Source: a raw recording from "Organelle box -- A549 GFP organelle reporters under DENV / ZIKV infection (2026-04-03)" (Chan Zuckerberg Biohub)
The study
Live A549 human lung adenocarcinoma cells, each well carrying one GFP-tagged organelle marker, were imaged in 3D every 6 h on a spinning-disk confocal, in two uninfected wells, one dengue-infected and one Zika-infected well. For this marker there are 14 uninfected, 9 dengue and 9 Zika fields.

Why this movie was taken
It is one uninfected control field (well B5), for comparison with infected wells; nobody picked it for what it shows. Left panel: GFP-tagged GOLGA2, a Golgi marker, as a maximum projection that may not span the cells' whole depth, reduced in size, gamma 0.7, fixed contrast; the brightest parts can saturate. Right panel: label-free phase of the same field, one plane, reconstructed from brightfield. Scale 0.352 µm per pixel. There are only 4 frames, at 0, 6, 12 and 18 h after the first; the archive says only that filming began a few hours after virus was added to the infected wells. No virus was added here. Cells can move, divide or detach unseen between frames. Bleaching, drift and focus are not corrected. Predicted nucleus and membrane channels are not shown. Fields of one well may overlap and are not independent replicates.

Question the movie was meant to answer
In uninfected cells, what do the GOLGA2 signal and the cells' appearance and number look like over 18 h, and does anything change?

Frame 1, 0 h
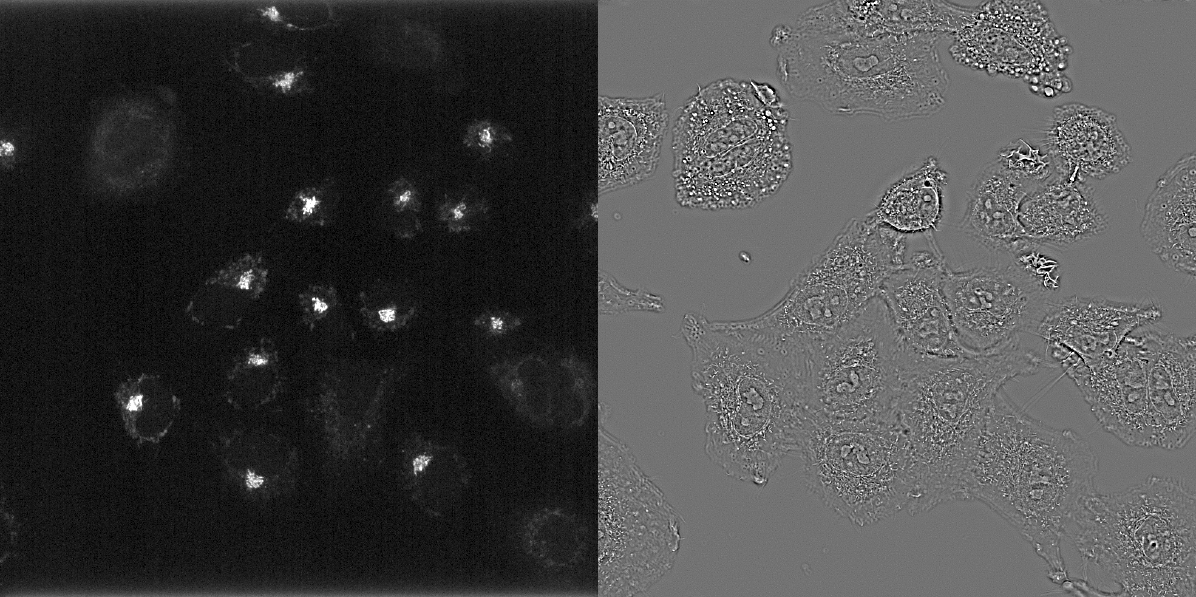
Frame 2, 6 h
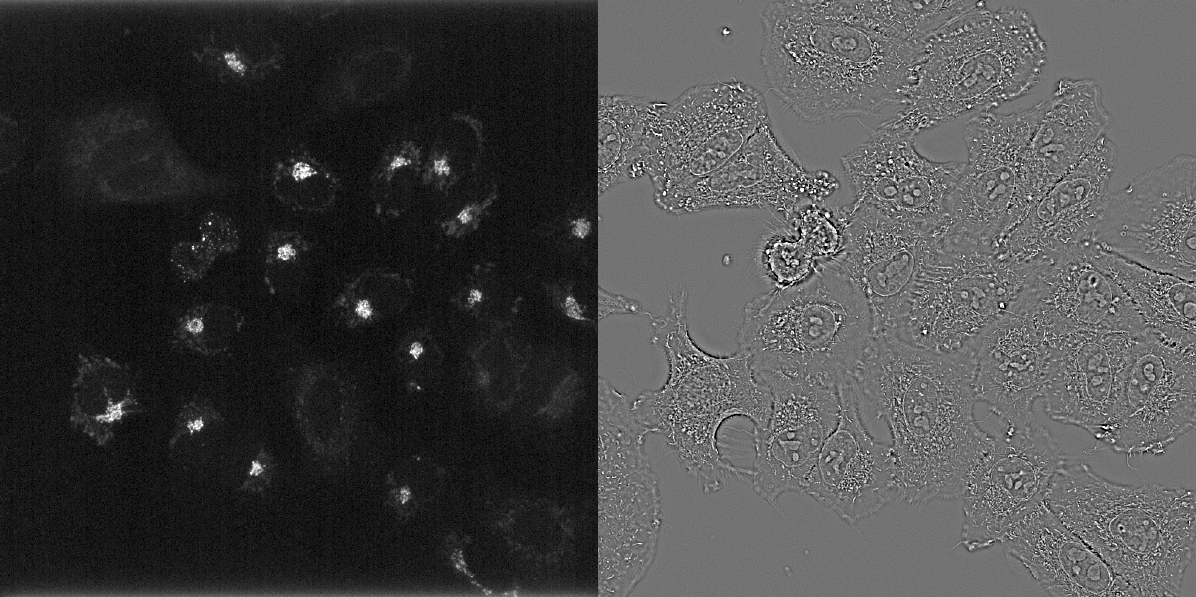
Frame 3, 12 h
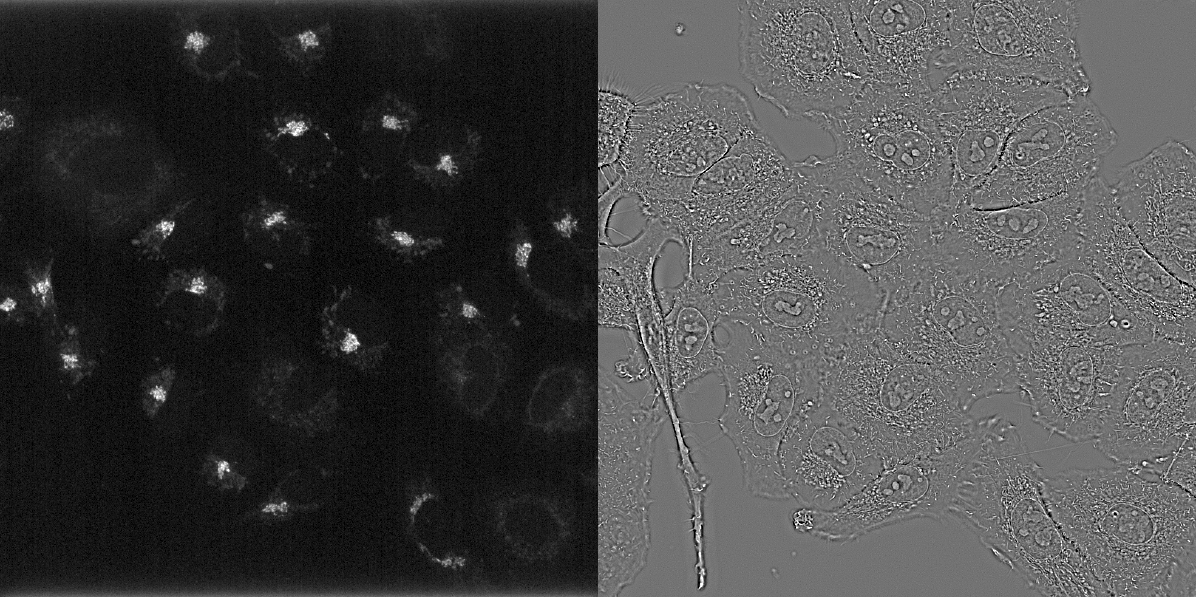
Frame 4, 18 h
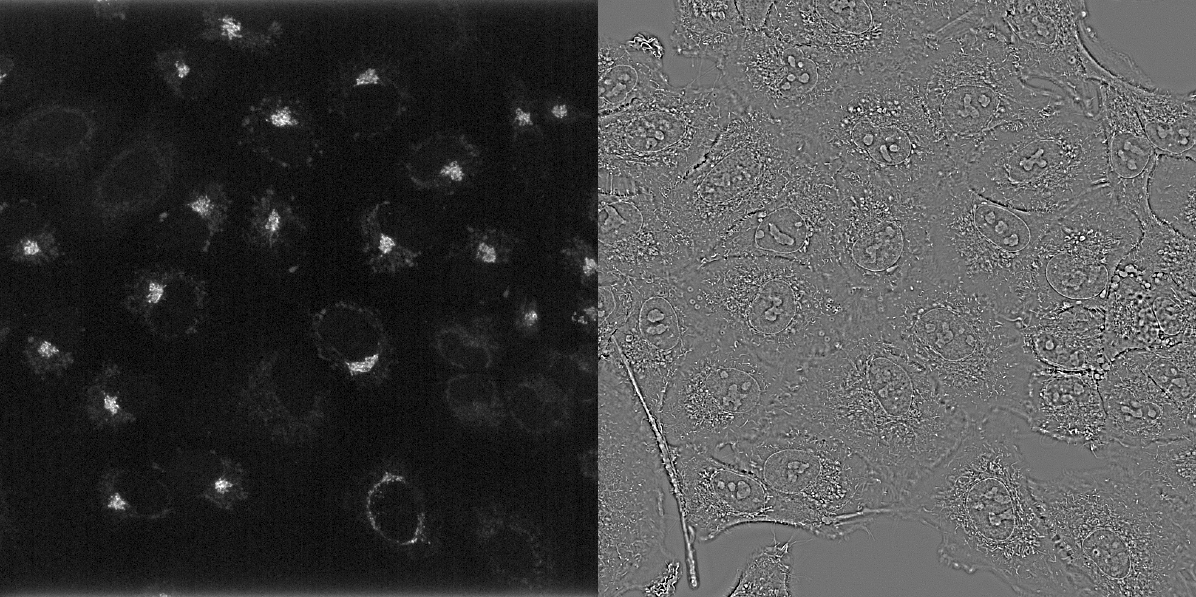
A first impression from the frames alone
An interphase Golgi progressively lines its nucleus over about 12 h. Seen: GOLGA2 is drawn out along the nucleus at 6 h, lines about 40-45% of the nuclear outline at 12 h and 55-65% at 18 h, leaving one side open, and the cell stays flat. Known: an interphase ribbon normally gathers at the centrosome through dynein and microtubules, and mitotic Golgi scatters into puncta in a rounded cell, which does not fit here. Inference: the ribbon is probably losing its single centrosomal focus and following microtubules anchored around the nuclear envelope or nucleated by the Golgi itself. Centrosome displacement, polyploidy, a slow G2 or early stress could also do this. It changes in one direction over three frames in an uninfected cell, so it also matters as a mimic of infection-induced Golgi remodelling.

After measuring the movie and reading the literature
One cell's Golgi spreads around its nucleus
In one uninfected lung cancer cell the Golgi already lined about 40% of the nuclear outline when first seen and about 65% twelve hours later, a shape known from cells preparing to divide, although this cell was not seen to divide and its cause was not tested.

No marker in this movie reports cell-cycle stage, centrosome or microtubules, and the cell is not seen to divide. Its cause is therefore untested, and the indirect tests I could run did not support the leading explanation.

What is seen: one labelled cell in this uninfected field has its GOLGA2 signal along the nuclear rim at 6, 12 and 18 h, while the cell stays flat with visible nucleoli. The same boundary, neighbour and similar nucleoli make it very likely one cell. Coverage of the fitted rim is 40%, 41% and 65%; none of 15 compact-Golgi outlines in the field exceeds 31%, and their median is 16%. The signal is unsaturated and none lies over the inner nucleus, so a simple overlap in projection is unlikely, though the maximum projection could still merge depths at the rim.

Limits: the widening is one step, from 12 to 18 h. The 6 h nucleus touches the glowing image edge, the 12 h label is two clumps with a weak bridge, and a threshold scaled to each frame's peak shows only a small rise. At 0 h the cell is outside the field.

The nearest paper opened, PMC7290758, describes this shape in RPE1 cells: compact in G1, extending along the nuclear envelope in S phase and largely encircling the nucleus in G2, by microtubules and without need of centrosomes. It measures nearly the same quantity. The shape is therefore a known one, and what remains is a single A549 example. The first reader's mechanism, loss of the centrosomal focus and spreading along perinuclear microtubules, agrees with that paper but cannot be tested here.

Against a cell-cycle cause in this cell: in six mitoses inspected, no clear wide crescent was found near the same position six hours earlier, although predecessors are uncertain. Coverage does not follow nuclear area among the compact outlines (Spearman 0.20, p 0.48), and 3 of 15 have equally large nuclei with low coverage. The state lasts at least 12 h. One cell in well A5 seems to return from a wide crescent to a compact cap without a division being seen. I put the cell-cycle reading at about 50%, ordinary reversible variation at 33%, a polyploid, slow or stressed cell at 12%, and identity or projection error at 5%.

Static partial crescents were measured in 2 of 3 other uninfected movies, but the three-frame widening was not found in any of five movies. Prevalence could not be measured because both censuses missed the known case. The practical point is modest: a crescent Golgi occurs without virus, so this shape alone is not evidence of infection.

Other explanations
1. Reversible variation in Golgi shape with cell movement and spreading, not tied to the cycle: about 33%. For: apparent re-compaction in uninfected1_5, no link between coverage and nuclear area, and this cell moves and its nucleus rounds up. Against: coverage outside the range of the 15 compact outlines; movement itself not tested against coverage.
2. Polyploid, slow-cycling or stressed cell with a lasting non-centrosomal Golgi: about 12%. For: 12 h duration. Against: ordinary flat appearance and a nuclear area within the field's range. No marker.
3. Different cells in the frames, or Golgi at another depth that only projects onto the rim: about 5%. Against: matching boundary, neighbour and nucleoli and no signal over the inner nucleus. A maximum projection could still merge depths at the rim; the z-stack was not available.
Mitotic scatter is excluded by visible nucleoli and nuclear rim and a flat cell. Infection does not apply: no virus was added.

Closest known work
Nearest: PMC7290758 (opened), Cells 2020, hTert-RPE1. Same: Golgi extends along the nuclear envelope in S phase and largely encircles the nucleus in G2; live imaging shows steady advance; the percent of nuclear perimeter with Golgi within 2 µm in a maximum projection (PER) is nearly the measure used here; it needs microtubules but not centrosomes. Captions of Figures 1-3 indicate they show this (figures not viewed). Differs: RPE1 not A549, RFP-TGN or antibody staining rather than live GFP-GOLGA2, with centrosome and cycle markers. Left as new: one A549 example, with cause untested.
PMC11853475 (passage opened): a caption says the Golgi encircles the nucleus in uninfected interphase fibroblast-like cells; no time course in that passage.
PMC10941482, PMC8834581 (abstracts only): G2 Golgi unlinking and Golgi-centrosome coordination.
PMC7725499 (abstract only): Golgi tethered to a nuclear-envelope microtubule organising centre in cardiomyocytes; not shown for A549.

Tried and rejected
Component-size census split the 12 h and 18 h crescents and missed them. Circle-fit census was dominated by puncta and compact caps and also missed them; neither is used for prevalence. Whole-frame phase correlation gave implausible shifts as cells move independently. Several ellipse fits in other movies landed off the nucleus. Nuclear area as support for a late cycle stage: rejected, no correlation among 15 compact outlines. Elongated Golgi before mitosis in uninfected1_3 as support: weakened, since its coverage was only 0.28 and other mitoses showed no clear wide crescent 6 h before.

